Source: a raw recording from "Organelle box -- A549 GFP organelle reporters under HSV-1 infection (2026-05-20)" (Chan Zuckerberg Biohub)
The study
Live A549 human lung adenocarcinoma cells, each well carrying one of eight GFP organelle markers, were left uninfected or given mCherry-tagged herpes simplex virus 1 (HSV-1) at MOI 3 and imaged on a spinning-disk confocal.

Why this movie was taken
It is one of 16 infected fields from well C5 with the RAB11A marker; nine uninfected fields come from well D5. The collection pairs organelle, label-free, virus and DNA images over time; this field was not chosen for what it shows. Panels: top left, GFP-RAB11A (recycling endosomes), maximum projection that may not span the whole cell depth; top right, label-free phase reconstructed from brightfield, one plane; bottom left, virus mCherry, which fills infected cells, one plane; bottom right, Hoechst (DNA), one plane. Eight frames, at 0, 3, 6, 9, 12, 15, 18 and 21 h after virus was added; 0.349 µm per pixel. Cells may move, divide or detach unseen between frames. Contrast is fixed, gamma 0.7, and bright parts can saturate; bleaching, drift and focus are uncorrected. Fields of one well may overlap and are not independent replicates.

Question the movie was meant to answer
Over 21 h after virus addition, do the RAB11A signal, cell shape, virus mCherry and nuclear DNA signal change, and if so when and in which cells?

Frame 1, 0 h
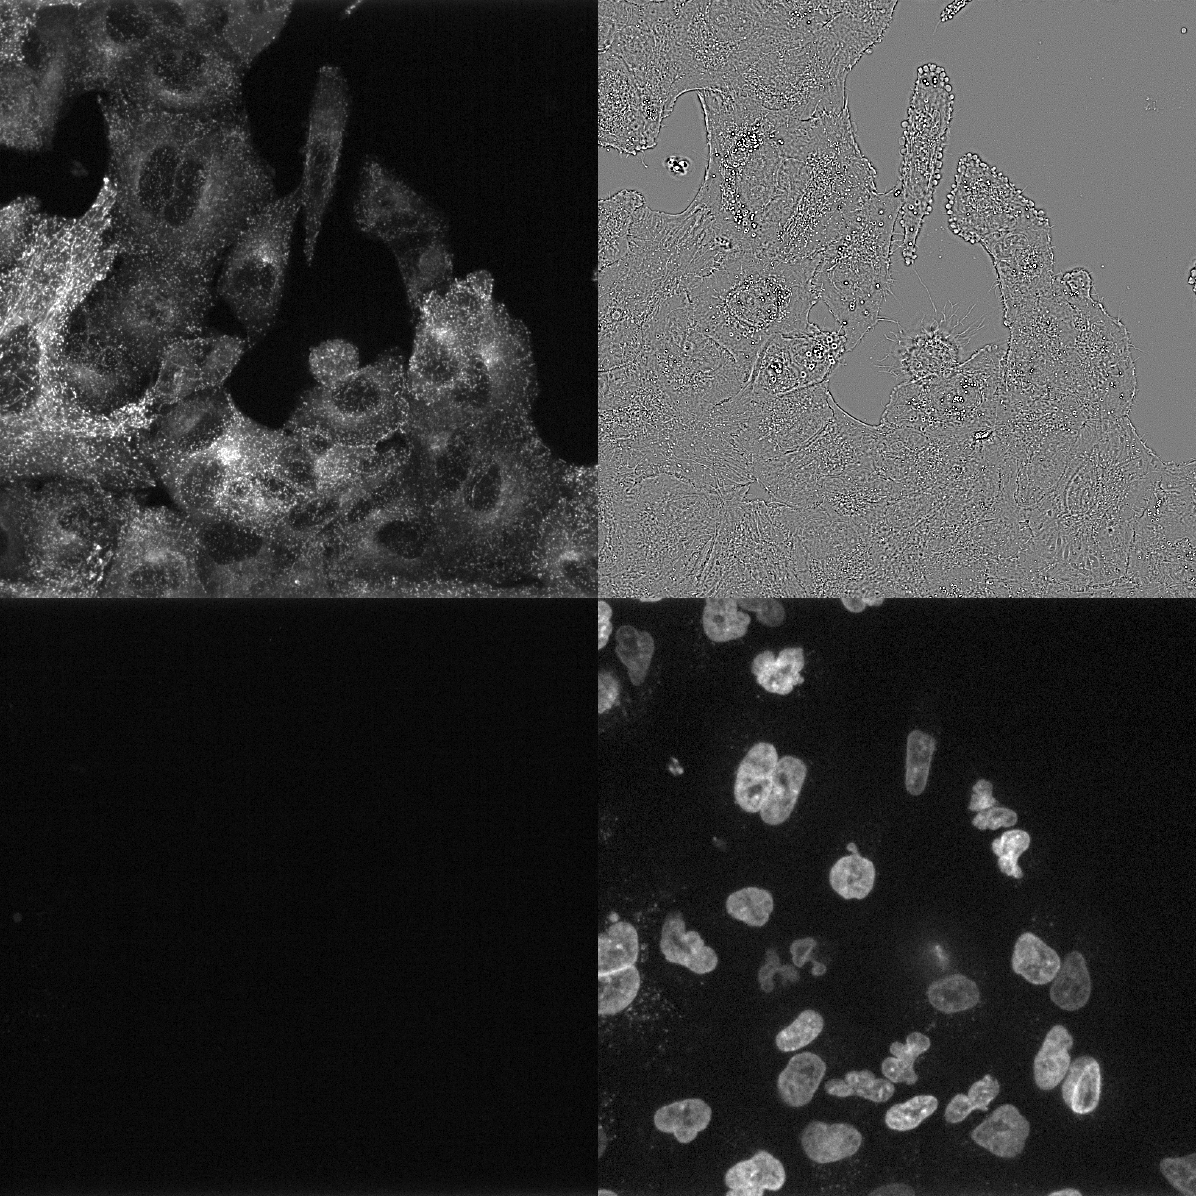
These A549 cells are lung epithelial-type cancer cells, and their GFP-RAB11A marks recycling endosomes. RAB11A is a small GTPase that returns internalised receptors and membrane to the cell surface, using carriers that move along microtubules to and from a hub near the centrosome. HSV-1 delivers its DNA into the nucleus, replicates it there, and in other cell types wraps new capsids in membranes derived from the trans-Golgi network and endosomes, with RAB11 implicated. The experiment therefore asks whether infection alters this recycling system, along with the nucleus and cell shape. At MOI 3, most cells should meet at least one infectious particle if delivery is efficient.

At 0 h the cells look uninfected: mCherry is at background, as expected before viral gene expression, although this cannot show whether virions have already bound. Most cells are spread in a sheet with open gaps. RAB11A puncta are scattered through their cytoplasm, with brighter juxtanuclear clusters in some, and levels differ widely between cells, probably reflecting uneven expression. Many interphase nuclei are smooth, but several are already lobed or fragment-like, so irregular nuclei later cannot automatically be blamed on virus. One rounded cell, held by retraction fibres, contains a compact DNA bar, consistent with a metaphase plate seen edge-on, so at least some cells are cycling.

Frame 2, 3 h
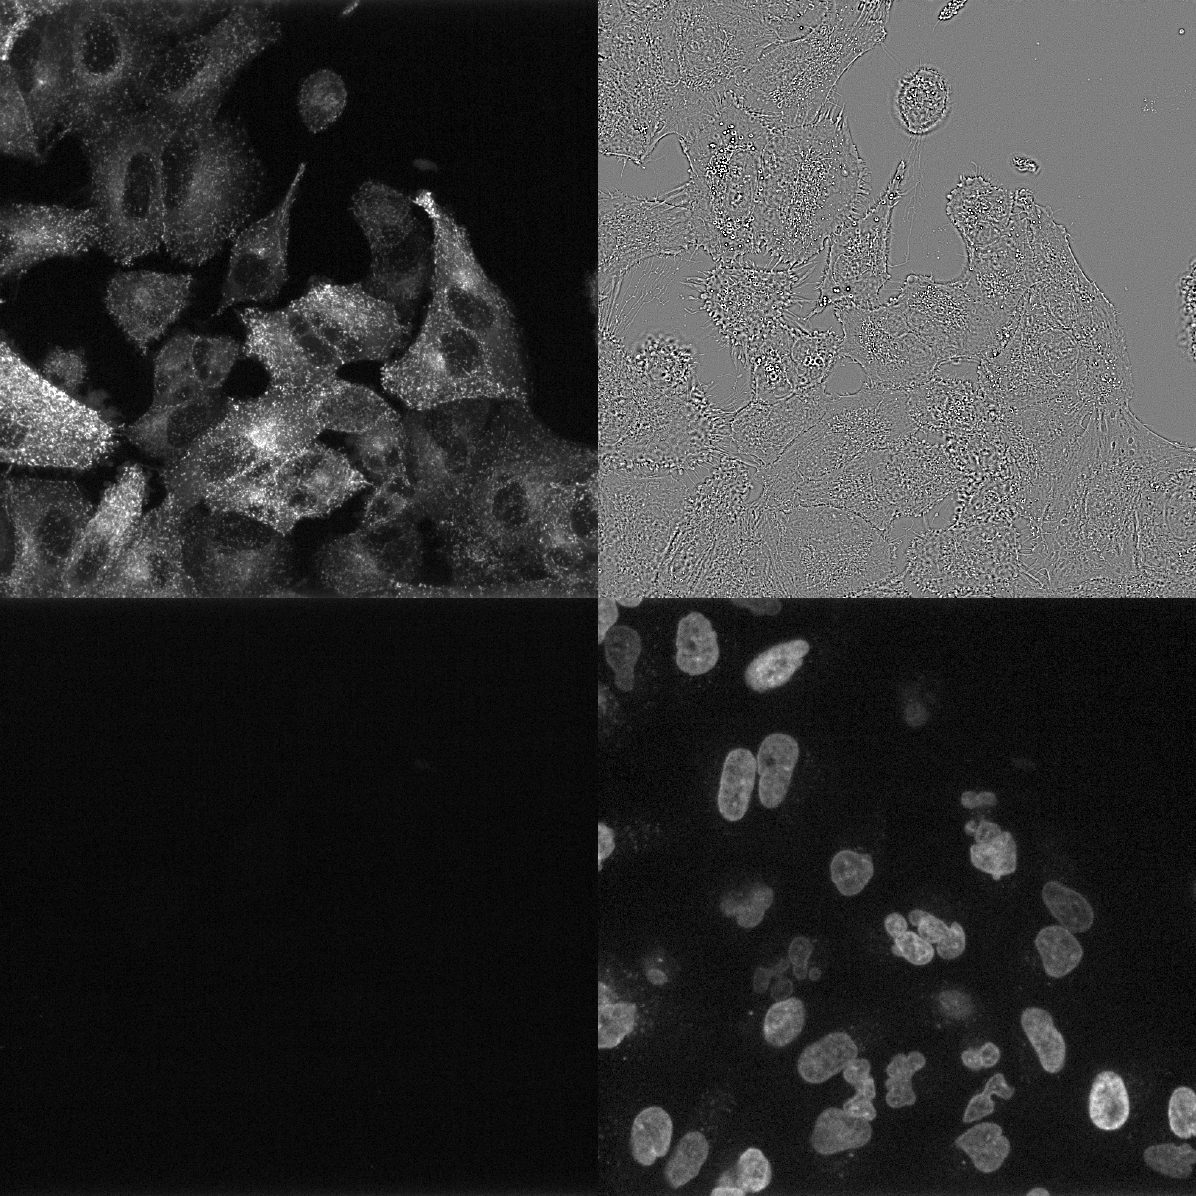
The infection is at the edge of detection by its reporter: nearly every cell remains at background, but averaged over whole cells, the spindle-shaped cell, the angular cell below and to its left, and the isolated round cell sit marginally above it. Immediate-early HSV-1 genes can be active by 3 h in other cells, and mCherry must still be made and mature, so this may be the first expression; a trace of autofluorescence cannot be excluded.

The cells themselves are remodelling. Several on the left have pulled apart, opening gaps, and the brightest RAB11A cell has become compact and sharp-edged. The isolated elongated cell has probably rounded, since a round cell now sits at its site, trailing long retraction fibres. Its DNA is too blurred to distinguish mitosis from detachment. Cell cover falls from about 67% to 61% of the field, whereas two uninfected fields spread into their gaps over the same hours (68 to 77% and 50 to 58%). Handling common to both wells therefore explains the retraction less well than exposure to virus, although they are different wells.

RAB11A shows no shared response: most cells keep scattered puncta, some keep juxtanuclear clusters, and one concentrates signal in a narrow protrusion, probably local membrane delivery. The metaphase-like cell is no longer rounded; lobed nuclei lie nearby, but their lineage is uncertain. Nuclei show no common change.

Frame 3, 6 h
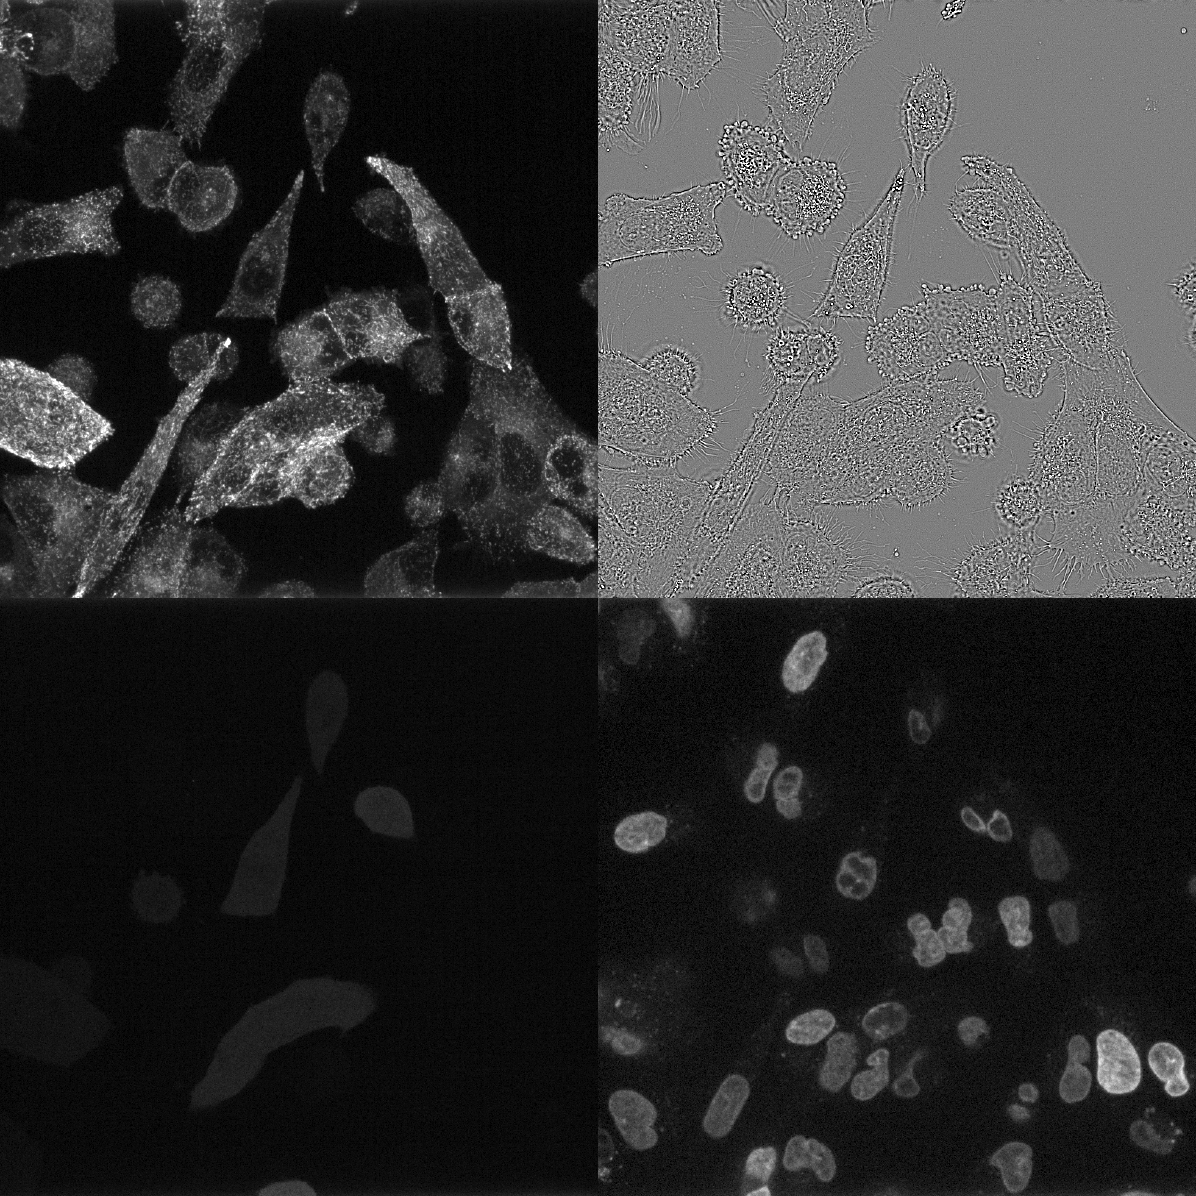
Viral gene expression has become visible: about eight cells now clearly contain faint mCherry, at differing levels, while most remain at or barely above background. These may be uninfected or simply slower to make detectable reporter.

In the spindle-shaped positive cell, Hoechst now surrounds several dark nuclear compartments where it was more even at 3 h. Its neighbours with mCherry show rim-like DNA too. In Vero cells, HSV-1 replication compartments coalesce from about 4 h and push host chromatin to the nuclear edge (PMC6832731), so this is probably their onset, though no viral DNA is labelled.

The sheet is breaking up as cells contract, round or elongate, many with blebbing margins, and cell cover drops from about 61% to 45%. They include an upper-left pair, with mCherry only barely above background, whose smooth nuclei have probably become smaller and constricted. Two uninfected fields keep spreading over the same interval, so virus probably drives this contraction, acting before the reporter is clear. The isolated round cell has respread as a teardrop, now mCherry-positive, so its rounding was reversible.

RAB11A puncta persist, but now line cell edges and some contacts, and form streaks along elongated cells, probably on microtubule tracks. Retraction alone could crowd endosomes this way.

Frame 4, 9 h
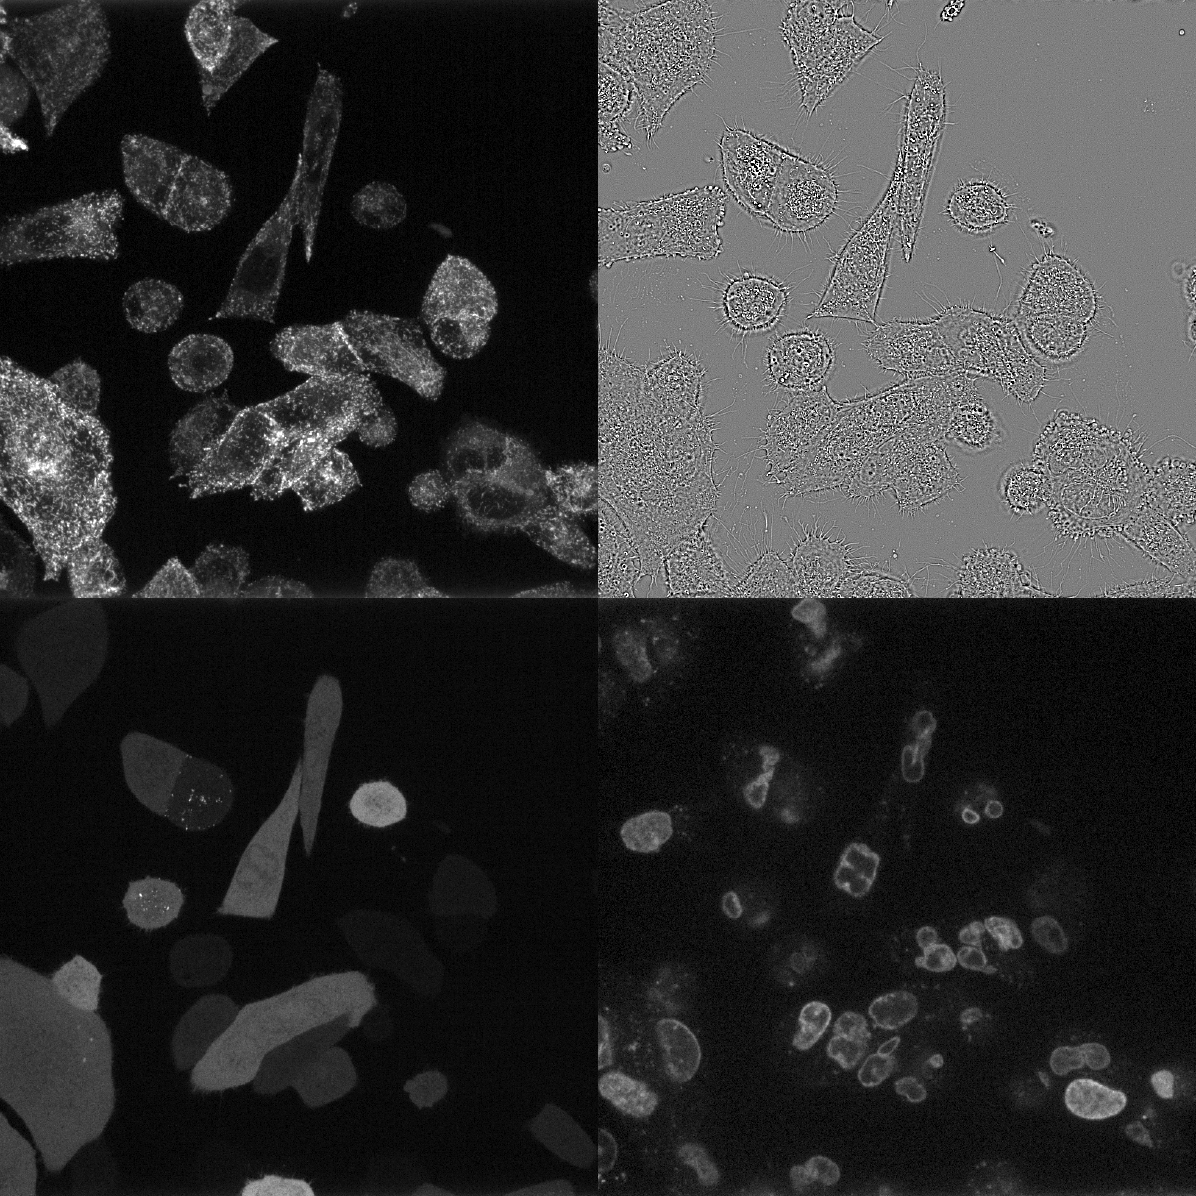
Infection is now advancing through its expression programme in most cells: those positive at 6 h have gained mCherry, about fivefold in the spindle-shaped cell, and many others have become faintly positive. The wide range of levels probably reflects different viral doses or start times. The upper-left pair, whose nuclei were already constricted when its reporter was barely detectable, is now clearly positive, so visible cell changes can run ahead of reporter build-up.

Bright mCherry puncta have appeared in that pair's dimmer cell, inside it and along its margin, and in the small left rounded cell; they could be aggregated reporter, virus-associated material or internalised debris.

The spindle-shaped cell's dark nuclear compartments have sharpened, leaving Hoechst in a rim and thin partitions. More nuclei now look hollow, consistent with expanding replication compartments displacing chromatin.

Shape responses diverge. The elongated right-hand pair has compacted and some cells are round, while the teardrop cell has elongated. The compact, RAB11A-bright left cell has apparently respread or fused with neighbours; continuous mCherry spans more than one nucleus, but overlap is possible.

RAB11A has not collapsed: puncta persist, a broad juxtanuclear cluster occupies that left cell, and signal lines the upper-left pair's contact. Their unequal mCherry argues against fusion there.

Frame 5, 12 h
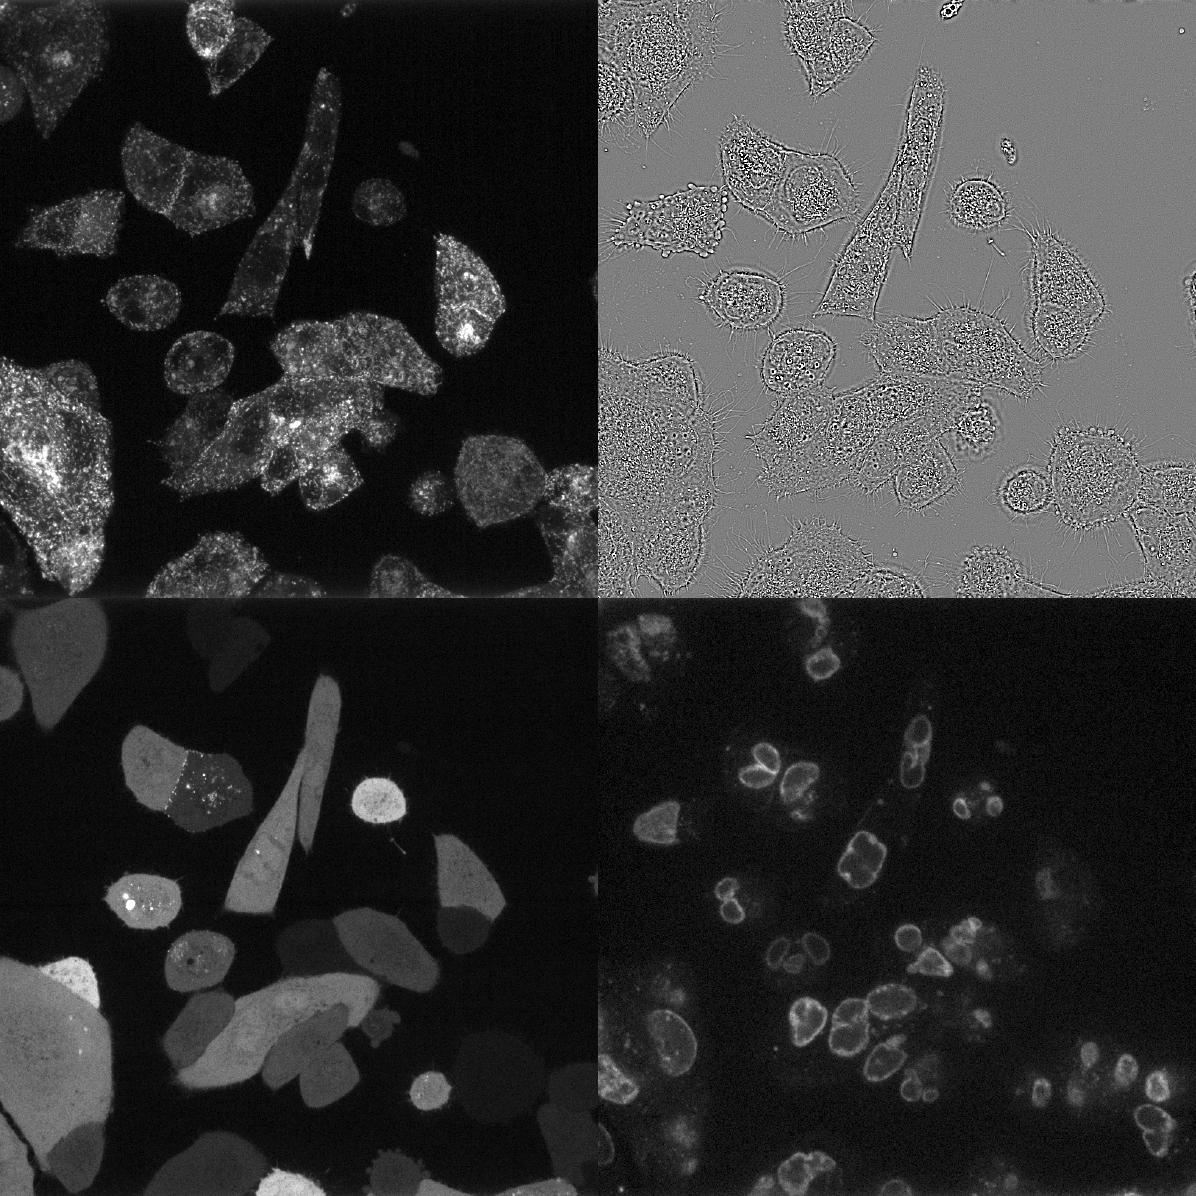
Infection is now in an advanced expression phase: most cells positive at 9 h hold more mCherry, and later starters, including the top pair and a large lower-right cell, are faintly positive. Sharp mCherry boundaries divide the right-hand pair and the lower end of the large left cell, so any fusion there is limited.

The spindle-shaped cell's partitioned dark nuclear compartments have merged into one broad cavity with a notched Hoechst rim, as expected if replication compartments coalesce. The upper-left pair's nuclei have also become ring-like.

Bright mCherry puncta have increased in that pair's dimmer cell. Many line its contact with its brighter neighbour and others its free margin, so they could be internalised reporter or virus-associated material, not necessarily from the neighbour.

RAB11A endosomes are gathering into stronger juxtanuclear clusters in several cells, most clearly in the dim lower member of the right-hand pair and the small cell below the central group, while puncta persist elsewhere, suggesting redistribution rather than loss. The left-edge cell, still without visible mCherry, has shrunk and is blebbing more widely; contraction and cortical blebbing can therefore occur in a cell whose reporter is silent.

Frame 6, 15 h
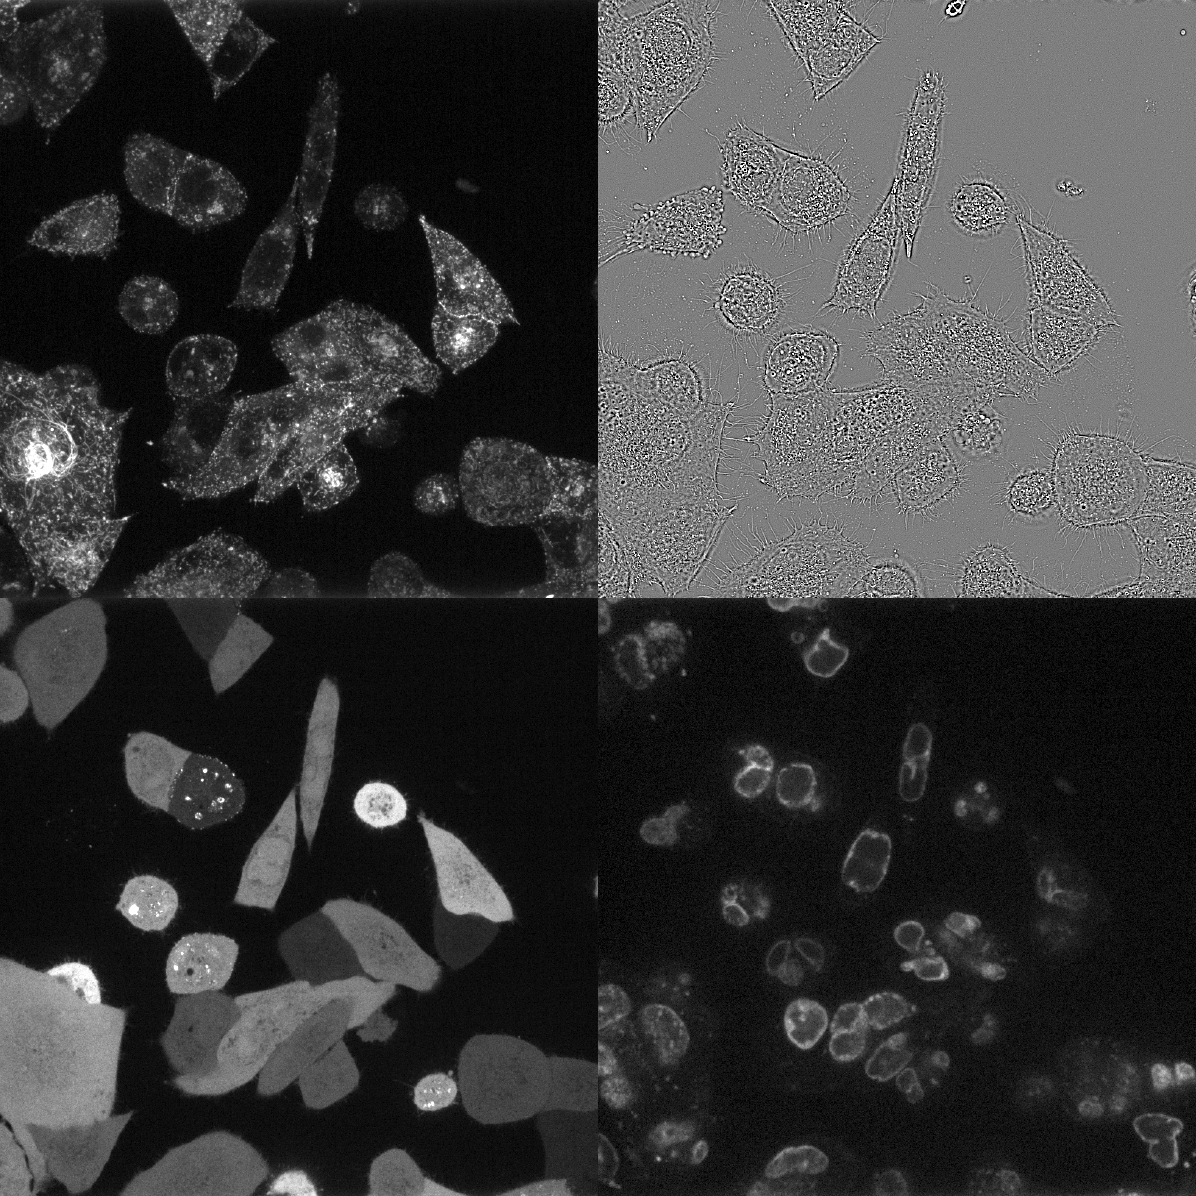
Infection is still advancing in the late starters: the large lower-right cell and its neighbour now show clear mCherry, as do the top pair, though unequally. In the shrunken, blebbing left-edge cell about 20 tiny mCherry puncta have appeared while its cytoplasm is barely above background. Such spots could be virus-associated material or debris taken up from outside before its own reporter builds up. Its nucleus looks smaller and more irregular, but dimmer, so condensation is not shown.

The clearest RAB11A change is in the large left cell. Its broad cluster has condensed into an intense juxtanuclear focus encircled by curved strands, with fine filaments extending outward. Recycling membrane has probably been drawn into tubules, perhaps along rearranged microtubules, though neither microtubules nor virus assembly is labelled. Compact clusters persist in the dim lower right-hand cell and the small cell below the central group, but only the left cell shows such strands.

In the upper-left pair's dimmer cell, small internal mCherry puncta have given way to fewer, larger bodies, some ring-shaped, while its cytoplasm stays dim. Merging endosomes or lysosomes could do this, but dots also stud the free margin and some bodies overlie the nucleus, so their source is unresolved.

The spindle-shaped cell has shortened, and its nuclear cavity has a smoother Hoechst rim. The dimmer upper-left nucleus has also rounded, as expected if replication compartments keep pressing chromatin outward.

